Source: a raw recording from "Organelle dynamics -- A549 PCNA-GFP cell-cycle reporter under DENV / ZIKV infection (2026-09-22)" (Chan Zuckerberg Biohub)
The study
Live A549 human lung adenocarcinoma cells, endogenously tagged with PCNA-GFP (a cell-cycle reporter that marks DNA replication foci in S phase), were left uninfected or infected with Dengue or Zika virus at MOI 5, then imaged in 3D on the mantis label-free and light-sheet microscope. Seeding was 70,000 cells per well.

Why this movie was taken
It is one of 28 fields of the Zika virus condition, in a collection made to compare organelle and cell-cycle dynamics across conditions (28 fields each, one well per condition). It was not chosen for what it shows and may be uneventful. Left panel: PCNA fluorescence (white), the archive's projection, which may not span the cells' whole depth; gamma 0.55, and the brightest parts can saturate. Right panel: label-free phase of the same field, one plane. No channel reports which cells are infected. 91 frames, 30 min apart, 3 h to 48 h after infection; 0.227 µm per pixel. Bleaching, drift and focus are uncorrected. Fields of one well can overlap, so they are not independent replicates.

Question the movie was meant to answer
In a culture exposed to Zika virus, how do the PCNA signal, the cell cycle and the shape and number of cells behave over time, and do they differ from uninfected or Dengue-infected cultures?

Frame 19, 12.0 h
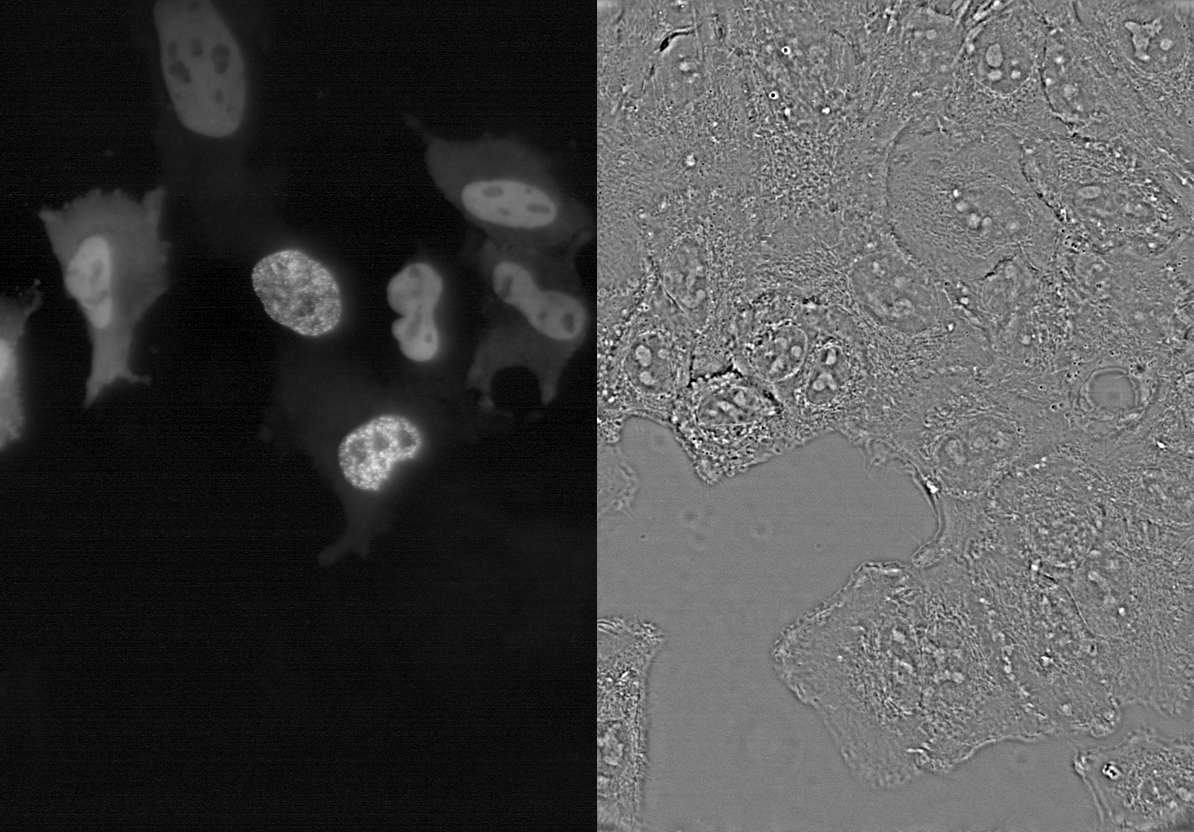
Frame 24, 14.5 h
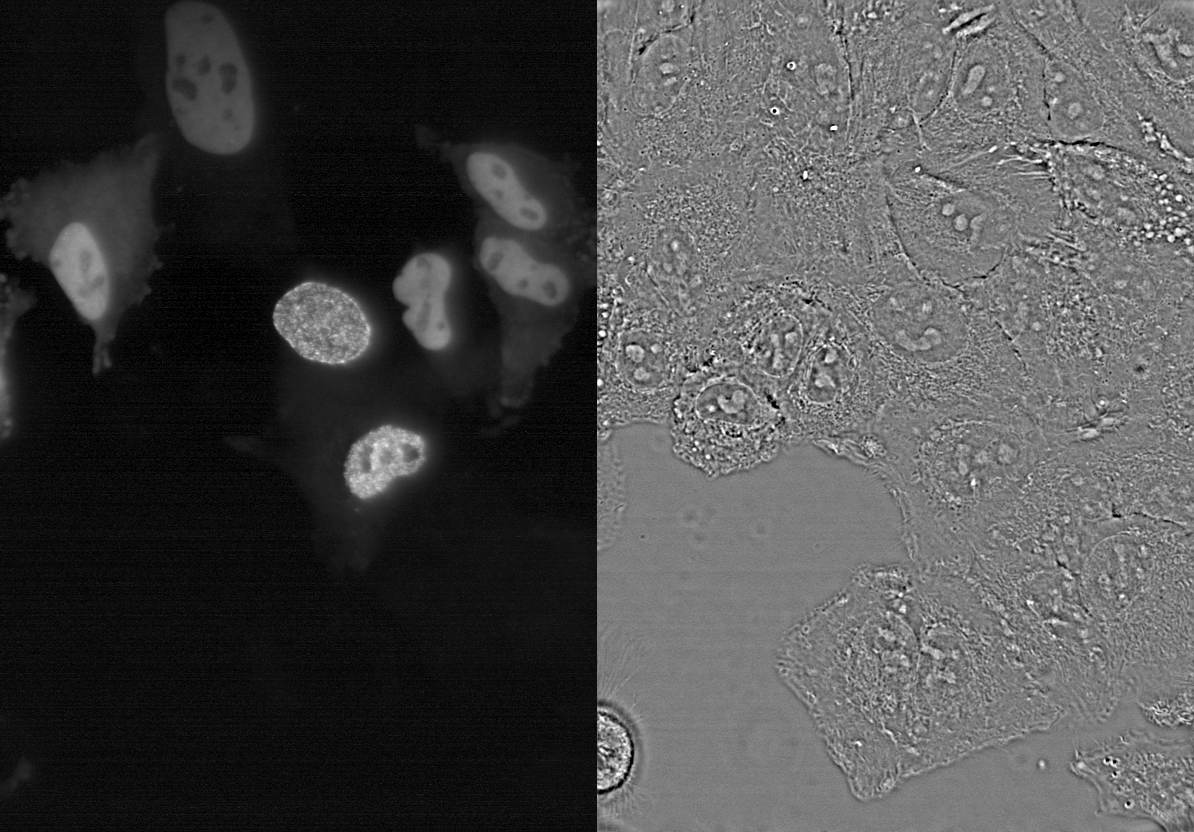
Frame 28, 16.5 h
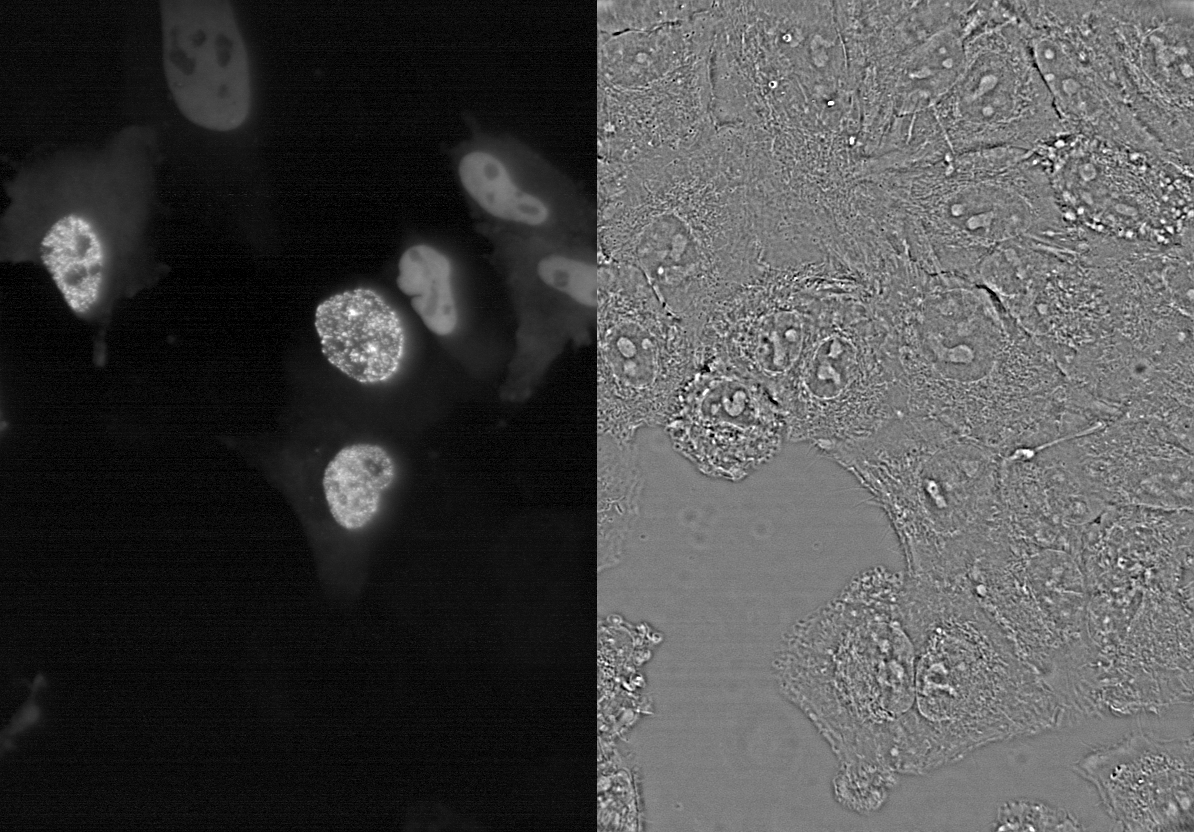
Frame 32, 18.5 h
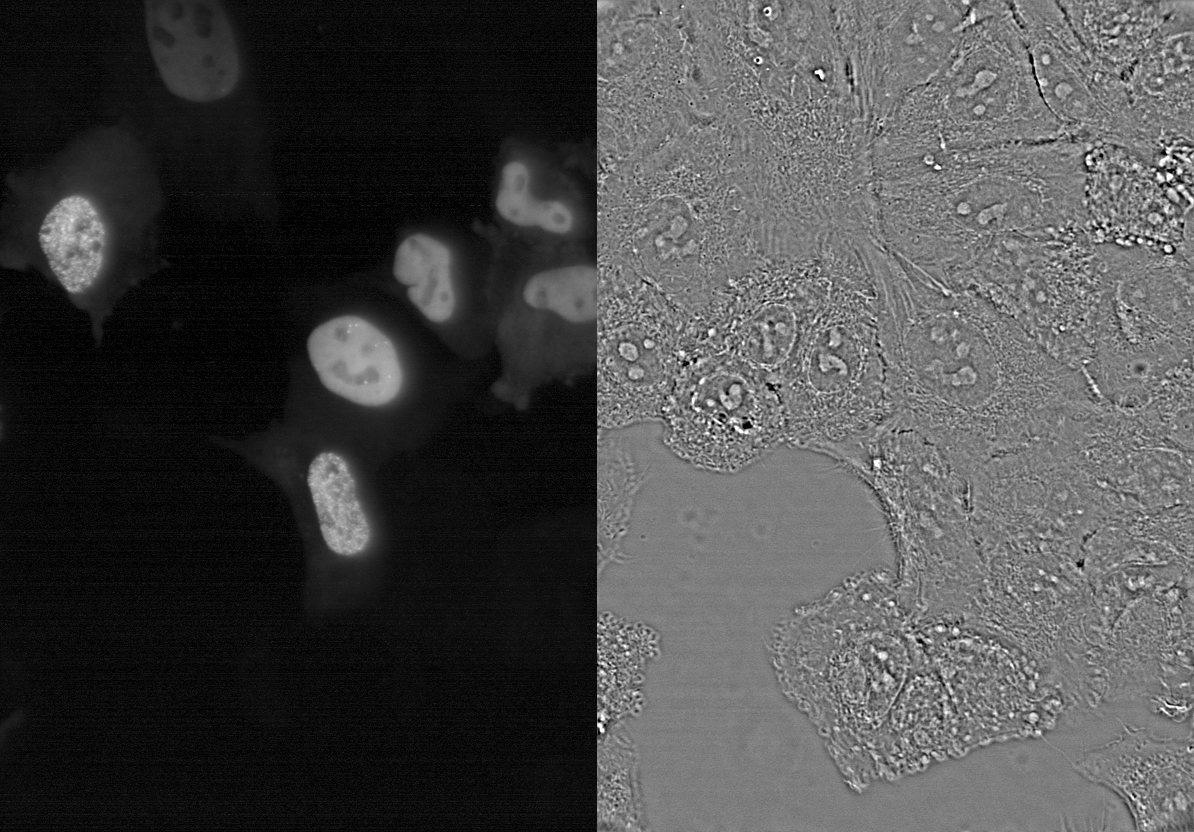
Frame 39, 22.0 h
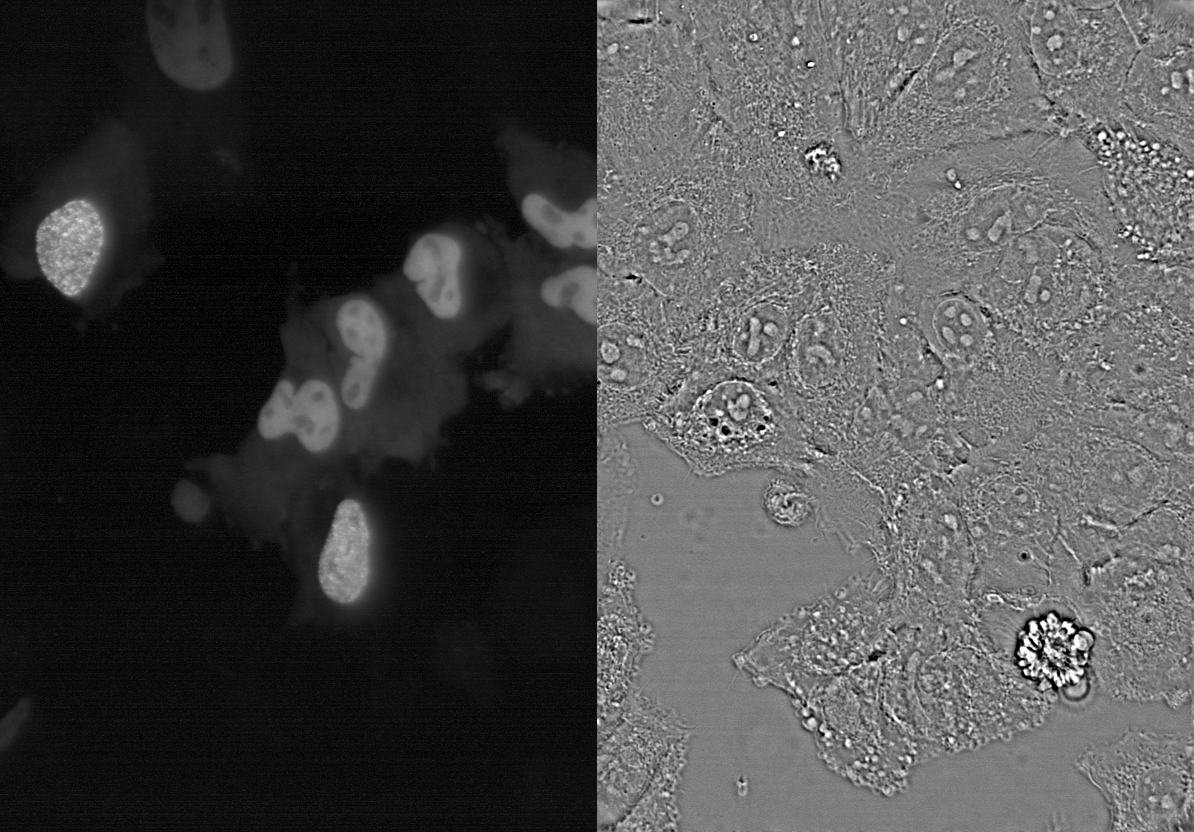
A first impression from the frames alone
One S phase fades out over about 18 h without a late-replication pattern while nuclear PCNA halves. Seen: PCNA foci appear at 11 h, then lose contrast steadily and are gone by about 29.5 h. No lined rim or large late clumps form, and no mitosis follows. By the measurements in the notes, nuclear PCNA falls to about half, whereas the oval nucleus more than doubled its PCNA during S. The oval and tailed nuclei in the same field passed through rim and clump patterns in about 11 to 13 h, and neighbouring nuclei held their signal, so bleaching or focus is a poor explanation. Established: early, mid and late S have distinct PCNA patterns. Inference: origins fired, but the cell failed to sustain replication. It may have lost PCNA through degradation or reduced synthesis (viral or ordinary stress, translation shutdown, p21 response) and withdrawn from S with partly copied DNA. The same cell later dies.

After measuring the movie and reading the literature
A cell starts copying DNA, then fades out
In a Zika-exposed culture, one cell switched on the spots that mark DNA copying, but over about 18 hours the spots faded and the expected late-stage pattern was never seen, whereas 18 of 18 other copying cells followed to the end of the process showed their spots strengthen first; why it happened, and whether the virus mattered, is unknown.

A cell copying its genome shows PCNA in changing patterns: fine foci early, a lined nuclear edge in the middle, coarse clumps late, then an abrupt return to a diffuse signal. The first reader reported one nucleus in a Zika-exposed well that began this sequence and never finished it.

What is missing comes first. There is no DNA, EdU, damage or viral marker and no z-stack, and the fade was seen in one cell. Incomplete replication is inference and the cause is untested.

The fade itself is in the pixels. Foci switch on at 11.0 h (contrast 0.06 to 0.19) and weaken: 0.11 at 18 h, 0.09 at 21 h, and the pre-S level of about 0.056 by 30 h. Projected nuclear PCNA first rises by about a fifth, then falls to about half its onset value. The nucleus grows until 18 h and then shrinks. No clumps and no division are seen, and the nucleus condenses at 42.5-45.5 h.

The comparison makes it worth recording. With the same measurement, 12 of 12 uninfected S phases and 6 of 6 others in Zika wells ended with a contrast rise, to 0.20-0.35. These nuclei were chosen by eye, and in three the final drop was judged by eye. A control nucleus dimmer than the target still showed strong clumps. Another control dipped to 0.08-0.09 in mid-S but then developed a rim pattern, so the dip is ordinary and the failure to recover is not.

Some measurements cut the other way. The target's mean intensity stays inside the range of other S phases, and integrated PCNA was roughly flat in three other S phases, so doubling is not the rule. A neighbouring daughter nucleus also dimmed, contrary to the first reader. Edge sharpness fell during the fade, though only to the level of in-focus nuclei without foci, and nucleoli stayed crisp. The cell retracted at 26.5-28.5 h, when PCNA fell fastest, but most contrast was already gone.

Could the projection make this? A projection that misses depth could hide late clumps or exaggerate the PCNA loss. Crisp nucleoli and matched edges make it less likely; only the stack can exclude it.

My reading is that this one cell stalled in or withdrew from S. Nothing ties it to Zika: 1 of 7 S phases in Zika wells against 0 of 12 uninfected is no difference.

The record has no paper. The nearest work opened shows gradual PCNA loss on entry into quiescence (PMC5464964); what remains new is a fade within S, in one cell. A549 replication stress is reported as G1 or G2 arrest (PMC11876327). The next step is blind scoring of S phases without a terminal contrast rise in all 84 fields.

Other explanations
1. S was completed with a late stage too faint or out of view for the projection (25%). For: control other7 E dips to 0.08-0.09 in mid-S and then regains a rim pattern, so a dip alone is ordinary; the projection may not span the nucleus. Against: the target does not recover; control other7 C has a lower mean (0.13-0.17) than the target ever had up to f64 (0.22) and still reaches 0.35, so low PCNA alone does not hide clumps.
2. Focus or nuclear height change (12%). For: the cell retracts at f48-52, edge sharpness falls from 0.25 to 0.17. Against: contrast was already 0.066 at f46, nucleoli stay crisp, edges match in-focus neighbours.
3. Bleaching (3%). Against: bilobed nucleus flat f3-57, left nucleus doubles f25-49. For: one daughter nucleus dims.
4. Uneven illumination as the cell moved about 180 px down the field (5%, for the intensity fall only). Not measured; a relative contrast measure should not respond to it, and sharp foci occur near y 700 in control other6.
5. Cause, if real: Zika infection, secondary stress, p21 or spontaneous replication stress. Cannot tell.

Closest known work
Nearest opened: PMC5464964 (passages opened). Endogenous mRuby-PCNA live imaging. Same: nuclear PCNA declines gradually (48 h serum starvation) as cells exit the cycle; heterogeneous single-cell PCNA after etoposide. Differs: quiescence after starvation; no fade of S-phase foci and no virus in the passages read. Left as new: foci fading within one S phase, in one cell.

PMC11876327 (passages opened): A549 mRuby-PCNA, replication stress and p21. Arrest is scored in G1 or G2, not as foci loss within S, in the passages read.

PMC9093132 (passages opened): Zika in human neural progenitors; gamma-H2AX rises, no ATM/ATR/Chk1/Chk2 activation, unscheduled mitosis. Different fate, cells and assays.

Abstract only, not opened: PMC5364389 (replication damage, p21, daughter G1 arrest); PMC7349641 (p21 and PCNA in S phase); PMC9937006 (coronavirus S-phase arrest through polymerase delta); PMC7619400 (PCNA/RFC depletion without the checkpoint, S phase does not finish).

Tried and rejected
- First tracker clipped lobes when foci were uneven (f17-25); re-run with grey closing. Residual clipping stated.
- Batch run of a check gave no output and was repeated in smaller pieces.
- Focus tested by edge sharpness and nucleolar depth: not favoured. High-frequency residual falls to 0.018, as in the non-S neighbour, but foci themselves add to it, so it is not an independent focus test.
- Bleaching tested against neighbours: rejected, though one neighbour also dimmed.
- Late pattern searched for in half-hour measurements f26-64: none.
- Fading S phases looked for in controls, including a crowded cluster in other6: none. The nearest, other7 E, recovers.
- Not done: Dengue movie and two Zika movies (five-movie limit), z-stack, illumination map, blind scoring.

